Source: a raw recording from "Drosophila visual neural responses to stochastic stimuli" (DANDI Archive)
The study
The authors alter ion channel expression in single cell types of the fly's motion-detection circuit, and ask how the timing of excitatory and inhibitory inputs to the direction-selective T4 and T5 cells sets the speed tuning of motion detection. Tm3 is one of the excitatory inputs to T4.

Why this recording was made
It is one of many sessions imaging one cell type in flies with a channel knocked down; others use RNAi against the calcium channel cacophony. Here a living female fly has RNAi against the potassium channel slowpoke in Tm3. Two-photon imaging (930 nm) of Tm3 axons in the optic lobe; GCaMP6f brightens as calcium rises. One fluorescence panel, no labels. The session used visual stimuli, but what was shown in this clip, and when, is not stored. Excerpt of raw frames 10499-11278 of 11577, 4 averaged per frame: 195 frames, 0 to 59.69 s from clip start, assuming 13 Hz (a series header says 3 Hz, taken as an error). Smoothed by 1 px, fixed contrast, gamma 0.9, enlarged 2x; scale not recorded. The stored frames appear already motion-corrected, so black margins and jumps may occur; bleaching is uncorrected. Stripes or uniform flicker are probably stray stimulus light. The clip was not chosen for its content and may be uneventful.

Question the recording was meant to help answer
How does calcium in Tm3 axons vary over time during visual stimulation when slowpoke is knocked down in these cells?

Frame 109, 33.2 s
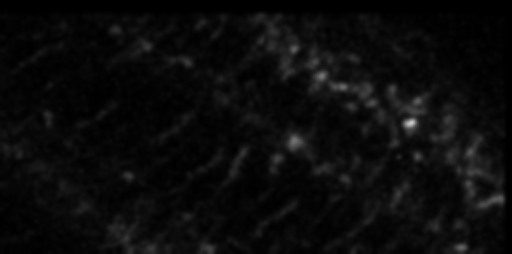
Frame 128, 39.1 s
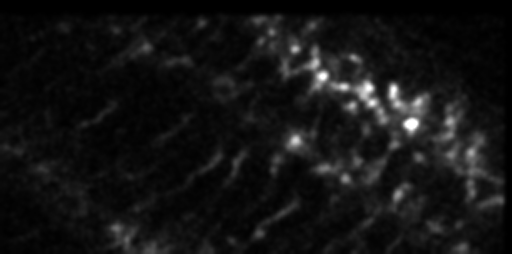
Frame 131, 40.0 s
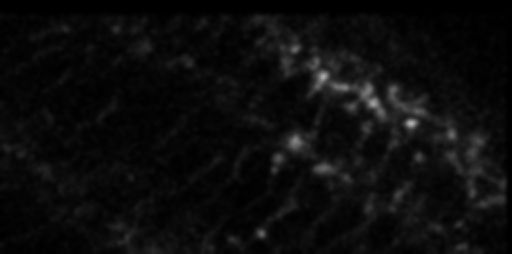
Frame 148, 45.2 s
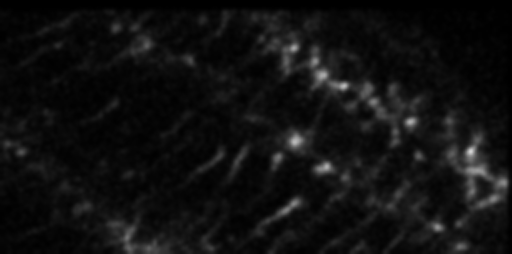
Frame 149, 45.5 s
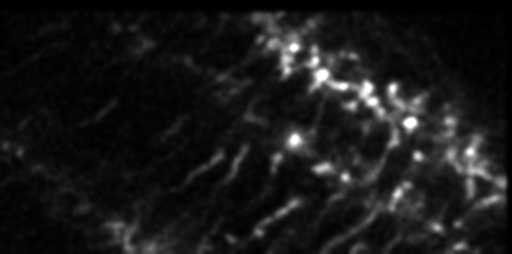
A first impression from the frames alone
Tm3 calcium reaches stimulus-like brightness without detectable stimulus light, but as brief peaks. Seen: at 39.1, 45.5 and 56.6 s outer-band swellings approach or reach display white, as they do while stray light flickers, yet they are dim again within about a second or two. The roughly 5 s plateaus of the first 25 s do not return. Established: Tm3 is driven by brightness increases and slowpoke helps repolarize membranes. Inference: Tm3 or its inputs may become spontaneously excitable in darkness, perhaps helped by slowpoke loss or behavioural state. Unseen light and focal shifts remain alternatives.

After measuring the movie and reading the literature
Fly vision cells burst locally after lights-off
In one fly, brightness-sensing nerve endings went quiet when the display light disappeared and then produced six one- to two-second calcium bursts, each in only part of the view, five of them about as strong as the earlier light responses; whether the eye was truly in darkness is not proven.

What cannot be tested comes first: there is no stimulus log, verified darkness, control knockdown, red marker or behaviour record, and none of the five other movies contains a lights-off stretch. This is one fly with six events.

Tm3 cells carry brightness increases towards motion-detecting T4 cells (established). In this slowpoke-knockdown fly, three plateaus of 4-4.6 s accompany stray display light and the visible row of arbors rises together. The stray light then drops in one step around 26 s and stays low.

The first reader's three events are confirmed. After about six quiet seconds the central outer band peaks at 39.4, 45.5 and 56.9 s at 1.04, 1.08 and 0.90 of its lit plateau, lasting about a second; a fourth at 50.2 s reaches 0.52. Swelling and lower axons of the region follow. Two further events, missed by the reader, occur in the upper-left arbors at 48.0 and 55.1 s, at 1.33 and 1.18. In 6 of 6 events the other region stays at or below 0.36. The same central structures brighten five- to sixfold and do not track movement.

A new check looked for hidden light. Background in the dark rises beside whichever tissue is active and not across the frame. That fits scatter and argues against a whole-frame flash reaching the detector. Averaging, clipping and excerpting cannot create these bursts, though they limit timing, peak size and rate.

Several measurements weaken the stronger reading. The two regions do not alternate more than chance (p 0.32). They also diverge in one of three lit plateaus, and the two ends of the row diverge in 14-80 of 195 frames in every other, lit, movie. Local activity is therefore not a signature of darkness across flies, and a dim pattern could have caused it here. Band ends in this fly never diverged by that criterion in 80 lit frames, against 10 of 108 dark frames.

I favour internally generated, local activity at about 55%, probably inherited from shared inputs (inference). Dim or patterned light is the main rival at about 30%. Behavioural state may contribute. The slowpoke link is untested, since no control or second dark recording exists.

The source paper could not be opened; the record mentions no dark activity. The nearest paper opened, PMC8891015, reports Tm3 luminance tuning and continuous Mi9 activity in darkness. Local, transient Tm3 bursts after lights-off are what is left as new, provisionally, since the search covered open papers only and missed pupal work I recall. Verified darkness with control RNAi, a red marker and tracked walking would decide it.

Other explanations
(1) Dim or patterned light still reaching the eye: ~30%. For: 8-bit steps of ~10 raw units hide light below roughly 15-20% of the former leak (inference); all five lit movies show region-specific responses. Against: no whole-frame background rise in events; peak times do not continue the 10 s cycle. A uniform dim flash is less likely than a pattern, because this fly's regions rose together in light (0 of 80 divergent frames).
(2) Focus or motion: ~5%. For: fine structure at the left changes around 25 s, with map correlation to the dark reference 0.83-0.88 in frames 81-86; upper-left signal correlates with dx at -0.29 and with speed at 0.23. Against: 5-6x rises in the same central structures, shift |r|<=0.10.
(3) Behavioural state as a contributor: ~15-20%, overlapping the main explanation; not recorded.
(4) slowpoke loss as the cause: ~15%, overlapping; untested.
(5) Entrainment to the earlier cycle: <5%. Central intervals of 5.1, 6.1, 4.5 and 6.9 s look regular (CV 0.19) but only by including the 0.45 rise; n=4.

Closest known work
Nearest opened: PMC8891015 (passages). Same circuit: Tm3 voltage follows luminance, and Mi9 stays continuously active in darkness. Differs: the dark activity described is continuous, in Mi9, by electrode; what is left as new is transient, local, light-response-sized calcium bursts in Tm3 after lights-off.
PMC7485980 (passages): L2 calcium under constant low light raised by serotonin; slow modulation, not local bursts.
PMC10168698 (passages): walking-related activity including an optic-lobe octopamine component; a possible state mechanism only.
PMC13211874 (passages): C2/C3 feedback; no matching dark activity in the passages read.
PMC3812233 (abstract only): waves persist in adult mouse retina when inhibition is removed; different animal and tissue.
From memory, untested: patterned stimulus-independent activity in the pupal fly optic lobe; searches 17, 24 and 29 did not return it.

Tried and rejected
Whole-frame flash, gain change or laser change: rejected by locality in 6 of 6 events and by background following the nearest active tissue. Motion: rejected for the central band, weaker for upper left. Anti-phase alternation of the two regions: tested and not supported (p 0.32). Divergence as a signature of darkness: not supported across flies (14-80 of 195 lit frames). Off-phase patch in rec_15982238 at 3.1, 13.5, 22.5, 32.3 and 43.1 s: near the stimulus period, so not counted as spontaneous.
Processing: averaging 4 raw frames (0.31 s) blurs onsets and lowers short peaks but cannot create bursts lasting 3-6 stored frames. Fixed display scale clips 0.7-1.9% of ROI pixels. The excerpt ends 34 s into the dark and ~300 raw frames before the recording's end, so event rate is not estimated. Stored motion correction could hide small focus changes. No repeated frames. Propagation within an event is not resolved.

